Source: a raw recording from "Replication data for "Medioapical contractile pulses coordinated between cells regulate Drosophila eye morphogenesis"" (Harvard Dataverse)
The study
The authors film the apical surface of the retina in intact Drosophila pupae, through the opened pupal case, while the cell lattice is remodelling. The collection covers wild-type eyes with F-actin and myosin II reporters, laser ablation in single lattice cells, and eyes overexpressing Rho1.

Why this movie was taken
It is one of several wild-type recordings with no listed stimulus. Grey is Utr-GFP, which reports F-actin. Each ommatidium has four central cone cells and two primary pigment cells, framed by secondary (edge) and tertiary (corner) lattice cells and bristles; nothing in the frames labels them. Single panel, 63x confocal, 0.085 µm per pixel (field about 51 µm wide), 144 frames about 6.2 s apart, about 14.8 min. Age is not in the file; the paper's measurements are at 28 h after puparium formation. Each frame is one plane, probably a projection of a thin apical stack, so depth is lost. Frames are lightly smoothed with one fixed contrast; brightness is not comparable between movies and may change with bleaching or focus. Straight black borders probably come from drift correction.

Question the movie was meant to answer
How, if at all, do apical F-actin and cell shape change over minutes in the unperturbed retina, and in which cells?

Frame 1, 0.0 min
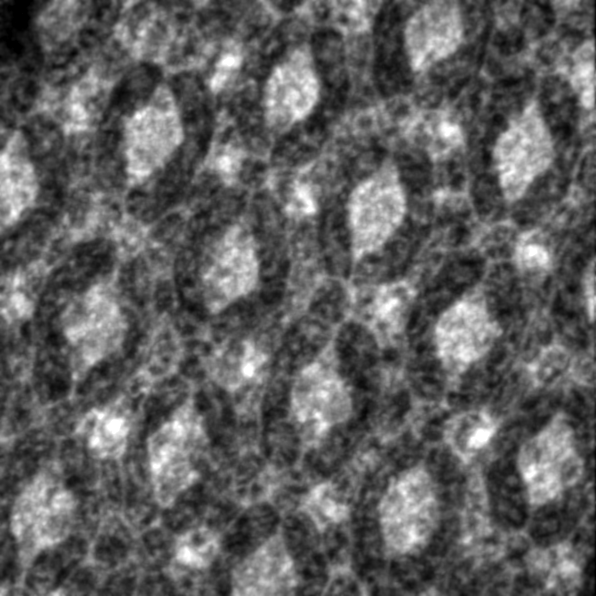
The pupal retina is a single epithelial sheet of repeating ommatidia, here seen at its apical surface with Utr-GFP bound to F-actin. The four cone cells of each unit probably form the F-actin-rich, lozenge-shaped core, although most of their mutual boundaries can't be resolved in the dense apical meshwork. Two primary pigment cells wrap this core as an actin-poor collar, and thin strands running from the core's tips probably mark where the two primaries meet. Between collars lie the narrow secondary and tertiary lattice cells, outlined by fine junctional actin and carrying a patchy apical network. The compact, very bright foci within the lattice are most likely bristle cells, whose shafts are built on actin bundles.

In other work on this tissue, medial-apical actomyosin pulses in lattice cells from about 26 h after puparium formation, actomyosin at their contacts contracts and grows in turn, and both are needed for lattice cells to reach their final shape; primary pigment cells pulse too [PMC12848579]. Branched actin is thought to counterbalance the contraction. This unperturbed recording asks which cells show such dynamics over minutes.

At the start, ommatidial cores and collars are established and regularly spaced, but the lattice looks irregular, with uneven widths and actin levels, consistent with remodelling still under way. A single frame cannot tell which actin-rich patches are transient and which are stable.

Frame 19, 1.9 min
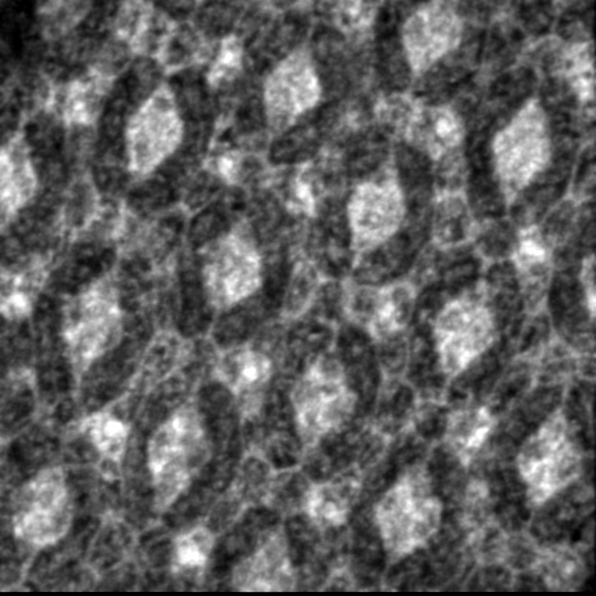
The lattice cells are changing apical shape along with their F-actin within two minutes, while the ommatidial framework around them holds. Between two ommatidia at upper right, a box-shaped lattice cell narrows from about 4.0 to 3.3 µm as its medial F-actin rises by roughly 40%. The rounded cell that shares its border, next to a presumed bristle, widens meanwhile from about 9.5 to 12 µm². This is what a medial actomyosin contraction stretching a neighbour would look like, but myosin is not imaged, and both outlines are blurred in the first half minute.

Between the two neighbouring ommatidia at lower left, network patches that were dense in the first half minute give way to a wedge of fine strands. This fits medial actin turning over between assembly and disassembly, although a slight focus shift could also sharpen the outlines.

Cone-cell actin is not uniform either. The lower-left core carries a concentrated patch along one edge throughout, with only a brief dip at 1.9 min, so one side of its cone-cell group keeps a local store of F-actin.

The primary pigment collars stay actin-poor, and the presumed bristle foci persist in place, although the actin around some of them rearranges.

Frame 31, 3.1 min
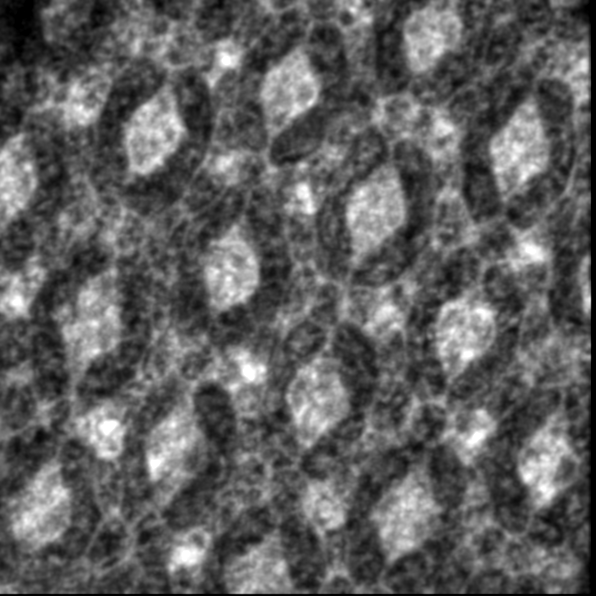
The lattice cells at upper right now sit in opposite states, one contracted and one expanded. The box-shaped cell finishes narrowing, to about 3.0 µm across and 10.5 µm² by 2.7 min, and its medial F-actin peaks at about the same time. It then holds that size to 3.1 min, keeping a tapered outline. The rounded cell beside the bristle stays wide, near 12 µm², with its medial F-actin at its lowest. Medial assembly in one cell probably drew in its borders while the neighbour, with little medial network, gave way.

Elsewhere the wedge of fine strands between the lower-left ommatidia has largely merged back into a patchy meshwork, so it was transient, consistent with continuing network turnover.

The cone cells of the ommatidium beside the box-shaped cell also change: actin progressively fills the upper tip of their core from about 2.5 min, making a rounder profile more lozenge-shaped. Probably the cone cells' apical actin extended there, rather than the whole core enlarging. In the lower-left core the bright edge patch persists, while actin on the opposite side thins.

Several primary pigment collars become better outlined while some presumed bristle foci soften. A small focal shift could do both, but it would not move neighbouring lattice cells in opposite directions.

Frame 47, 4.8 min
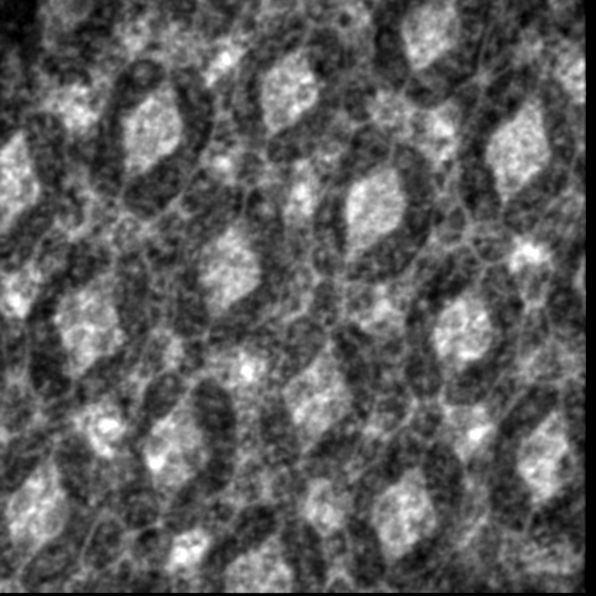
The lattice cells at the junction between the upper-right ommatidia exchange roles in their medial F-actin, with little change in size. The narrowed box-shaped cell loses some of its medial network, and from about 3.9 min its lower part resolves into a small, rounded polygon with a dimmer interior. It does not enlarge, so medial loss here is not yet followed by re-expansion. The rounded cell beside the presumed bristle does the reverse: its medial F-actin climbs by about a third to a peak near 4.3 min, crossing the cell as a dense band by 4.8 min. Its outline persists, and its area changes little. The network is therefore rebuilt in this expanded cell without an immediate contraction.

Cone-cell actin keeps shifting as well. The core just below the field's centre fills its upper tip, while the one to its upper right loses its lower tip and looks rounder. Opposite changes in neighbouring ommatidia argue against a uniform focus change, although local tilt remains possible. Core positions hardly change, so remodelling remains local rather than displacing whole ommatidia.

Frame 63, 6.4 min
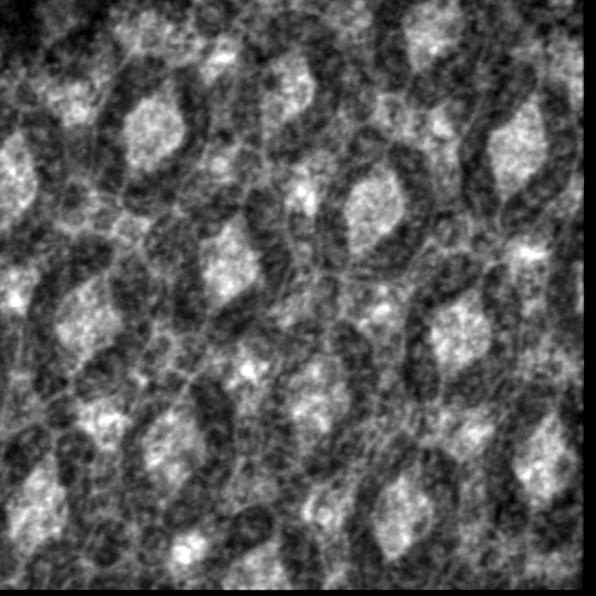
The lattice cell beside the upper-right bristle starts to contract, after its medial network was rebuilt. Its outline holds near 12 µm² until about 5.3 min, then draws in to roughly 10 µm² by 6.4 min. At the three-way junction between the left-hand ommatidia, another small lattice cell resolves from diffuse meshwork at about 5.7 min as a ring with a dim centre, then fills with F-actin by 6.4 min without changing size. Its neighbours stay dimmer, so adjacent cells are probably at different phases of medial assembly. In the cluster below, a small, dark-centred ring sharpens at about 5.3–5.6 min and then fades into paler polygons.

Cone-cell actin changes cell by cell. In the topmost central core, one sharply bounded compartment at its upper left goes dark from about 5.5 min while the rest of the core stays bright; probably a single cone cell has lost its apical network. The core just below the field's centre loses its filled upper tip, its upper-right neighbour regains a more even fill, and the bright edge patch in the lower-left core begins to disperse after 6 min. Local tilt could contribute to the tip changes, but not easily to one dark compartment. The cores and presumed bristles stay in place.

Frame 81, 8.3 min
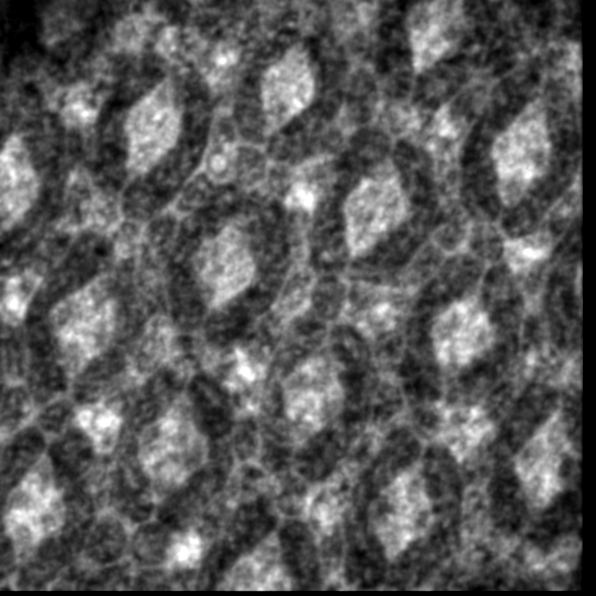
The lattice cell beside the upper-right bristle reverses from contraction to expansion. It shrinks to a minimum near 9 µm² at about 7.2 min, roughly a quarter below its size at 5.3 min, and has regained some area by 8.3 min. This is a measurable contraction followed by relaxation, although the movie cannot show which forces drive each phase.

At the left-hand three-way junction, the compact cell stays packed with F-actin to about 7.3 min while its border blurs. The network then thins, and an outlined profile with dim gaps returns by 8.1–8.3 min, so the filled state lasted about a minute. Along the lower-right flank of the ommatidium above, F-actin gathers into a continuous border from about 7.0 min, thickening transiently at one vertex near 8.0 min. A presumed bristle beside this border resolves into a bright centre within a ring, perhaps a shaft with its surrounding socket cell, although better focus there could also reveal it.

Cone-cell actin also redistributes. The topmost central core refills its dark upper-left compartment by about 7.7 min, and the upper-left core changes from rounded to a narrower lozenge, while the core below it loses its filled upper tip. Ommatidial positions remain stable.

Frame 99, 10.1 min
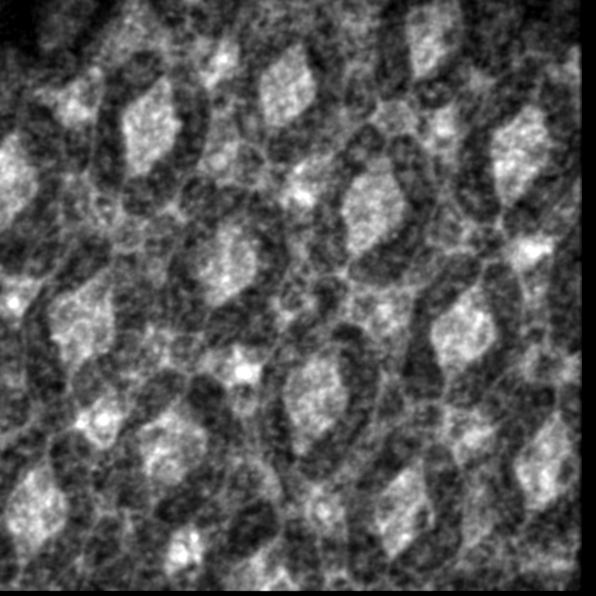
The lattice cell beside the upper-right bristle completes its re-expansion, reaching about 10.4 µm² near 8.9 min and so recovering roughly half of the area it had lost. A small dip afterwards is too slight to call a second contraction. Near the top right, the lattice cell between the ommatidia goes the other way. It holds a dense apical network at 8.3 min and draws in from about 8 to 6.5 µm² by 9.8 min, becoming a compact, actin-filled polygon with straight borders. This is probably a contraction after its medial network had assembled.

Beside the central presumed bristle, the strip cell on its left, filled with meshwork at 8.3 min, gradually breaks up into a dim centre surrounded by bright patches by 10.1 min. Its small, darker neighbour rounds into a distinct ring near 9.8 min. Medial disassembly probably explains the first change. The border along the upper-left ommatidium stays traceable and the bristle beside it keeps its bright centre, so both outlast the moment when they first sharpened.

Among the cone cells, the core below centre sharpens its upper tip near 8.9 min, then rounds there and fills its lower end, again suggesting redistribution or local tilt. Ommatidial positions still hold.

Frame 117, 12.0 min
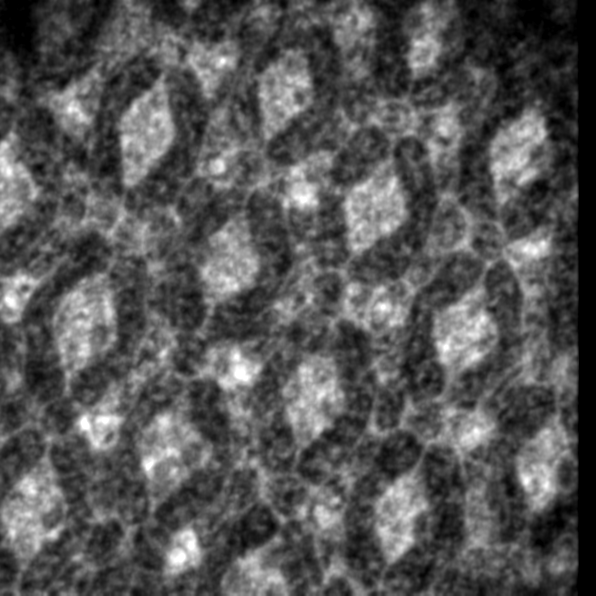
The cone cells of the lower-left ommatidium are reorganising their apical F-actin in a way that separates one cell from another. Actin gathers into an oblique streak across the core's lower half at about 10.3–11.1 min, then the streak breaks up, leaving a paler, rounded compartment with an actin rim at the lower end and a dimmer one beside it by 12.0 min. These are probably individual cone cells with different medial actin levels. A slight focal shift could help expose them.

The lattice cell to this core's right goes through a contraction. It draws in from about 11.4 µm² at 10.2 min to 9.2 µm² at 11.3 min, and its medial F-actin peaks at about 10.8 min, midway through, then falls by about a third. By 12.0 min it has begun to widen again with a dim interior. Actin rising during the shrinkage and falling before recovery fits a medial pulse. The actin-filled polygon near the top right relaxes over the same period, enlarging by about 15% as its interior becomes streaked. The presumed bristle left of the core shifts its actin from a central focus toward its upper edge, although it stays in place.

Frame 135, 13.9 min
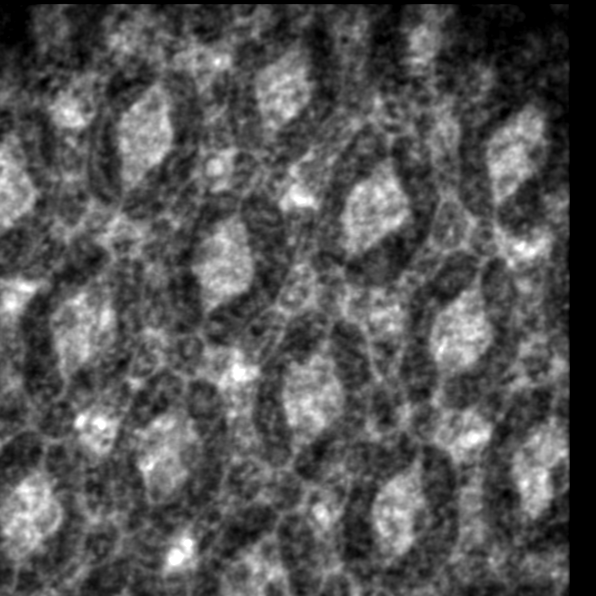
The lattice cell beside the upper-right bristle contracts again. Its medial F-actin climbs by about a fifth between 11.8 and 13.0 min, and its outline then draws in from nearly 10 to 8 µm² by about 13.7 min, the smallest it has been. Medial assembly probably drives this, although the bright bristle pressing on one side blurs that border. The cell to the right of the lower-left ommatidium instead keeps widening, from about 10 to 11.5 µm², so distant lattice cells are out of step.

Below the presumed bristle right of centre, a patchy strip resolves from about 12.9 min into a wedge whose two actin borders converge on one vertex. The borders persist to 13.9 min around a dimmer interior, which probably reflects medial actin loss; the bristle's bright centre blurs meanwhile, so a focal shift could contribute. Near the right edge, oblique strands and a patch give way by about 12.6 min to a dim-centred lattice cell. It becomes more angular and its interior dims further, but it stays outlined at about the same size.

In the lower-left ommatidium, the pale, rounded compartment has faded into a more even cone-cell meshwork, through either actin redistribution or focus. Pigment collars and ommatidial positions still hold, keeping the visible changes local.

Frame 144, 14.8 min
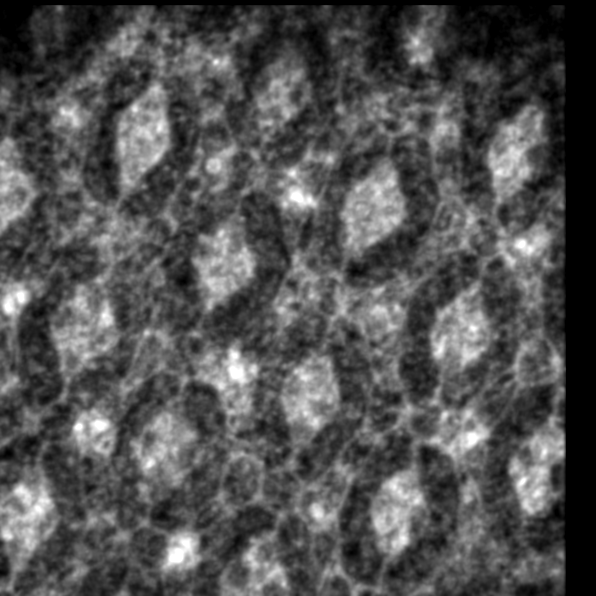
The lattice cells are still pulsing out of step as the recording ends. The cell to the right of the lower-left ommatidium completes its recovery, reaching about 12.5 µm² with a full polygonal border by 14.8 min, slightly more than before it contracted. The cell beside the upper-right bristle widens a little from its minimum, while its box-shaped neighbour fills with medial F-actin and its border blurs without a clear change in size. The cell near the right edge keeps its angular outline and enlarges slightly. Between the left-hand ommatidia, small rounded profiles give way from about 14.3 min to one tapered cell bounded by long oblique actin strands, and the wedge below the bristle right of centre fills in again. The topmost central core fades along with the whole upper edge, which suggests local focus or tilt there.

Over nearly 15 minutes, several lattice cells changed area by a fifth to a quarter, and two of them contracted and re-expanded with outlines clear enough to follow. Cone cells redistributed actin within cores whose actin-filled area varied only by several per cent, and pigment collars and ommatidial positions held. The movie thus supports lattice contraction–relaxation cycles, but without a myosin reporter it does not show what drives them.

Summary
The pupal retina is an epithelium in which cone and primary pigment cells form repeated ommatidia, and narrow lattice cells tie them together. In other work, pulsed medial actomyosin and the growth and contraction of cell contacts shape this lattice [PMC12848579]. Here individual lattice cells contracted and relaxed as their apical F-actin turned over. An upper-right, box-shaped cell narrowed by about a quarter in the first 2.7 min as its medial F-actin rose, while the cell sharing its border widened. That neighbour later shrank from about 12 to 9 µm² between 5.3 and 7.2 min, recovered to about 10.4 by 8.9 min, and contracted again near 13–13.7 min. A cell right of the lower-left ommatidium went from about 11.4 to 9.2 µm² between 10.2 and 11.3 min and reached 12.5 by 14.8 min. These cells were out of step.

Cone cells redistributed actin within cores whose actin-filled area varied by only 4–8%. In the topmost central core one compartment went dark at about 5.5–7.2 min and refilled. Primary pigment collars stayed actin-poor, although their outlines varied in clarity. Presumed bristles and ommatidia held their positions relative to one another. Fading along the upper edge was progressive, steepest late on, and spared the lower half, so it probably reflects focus or tilt rather than bleaching or biology.

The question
The movie answers it in part. Apical F-actin patterns change within about a minute in the unperturbed retina. Measured over the whole field, absolute fluctuation is similar in lattice and cone cells; relative to its mean signal the lattice fluctuates more (about 11% against 7%). Opposite changes in neighbouring cells argue against a uniform focus shift.

Cell shape changes too, in lattice cells. The frames around 0–2.7, 5.3–8.9 and 10.2–14.8 min show it best. Two cells contracted and re-expanded over roughly 3.5–4.5 min, and a third, near the top right, probably did. Areas come from actin outlines of a few cells, so exact values are approximate, and the box-shaped cell's upper border is too unclear after about 5 min to follow. Medial actin rose during or before some contractions, but this was not consistent enough to establish a fixed order. Without myosin, a membrane marker or depth, the movie cannot tie the shape changes to force.

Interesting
1. Cone cells may differ in apical actin. One compartment of the topmost central core lost and regained its actin within about two minutes, and dim compartments recur in other cores (lower-right core at 0.0 min; lower-left core near 12.0 min). One cone cell might pulse its medial actin on its own, or lie deeper. Low to moderate confidence. Test with a junction marker, full z-stacks and per-cell intensity across many ommatidia.

2. Adjacent lattice cells may exchange area. In the first 2.7 min the box-shaped cell contracted while the cell sharing its border widened, which could mean contraction in one cell stretches its neighbour. Moderate confidence in the opposite changes, low in mechanical coupling, because one pair shows it once. Segment cells with a membrane reporter, cross-correlate actin, myosin and area, then ablate actin in one cell and follow its neighbours.

3. Presumed bristle cells keep their positions while their actin changes form: a bright centre within a ring at 8.3 min, and a shift toward one edge near 12.0 min. They might anchor the lattice while remodelling internally. Low confidence, since focus could mimic this. Test with shaft and socket markers in z-stacks, and by comparing lattice dynamics where bristles are absent.

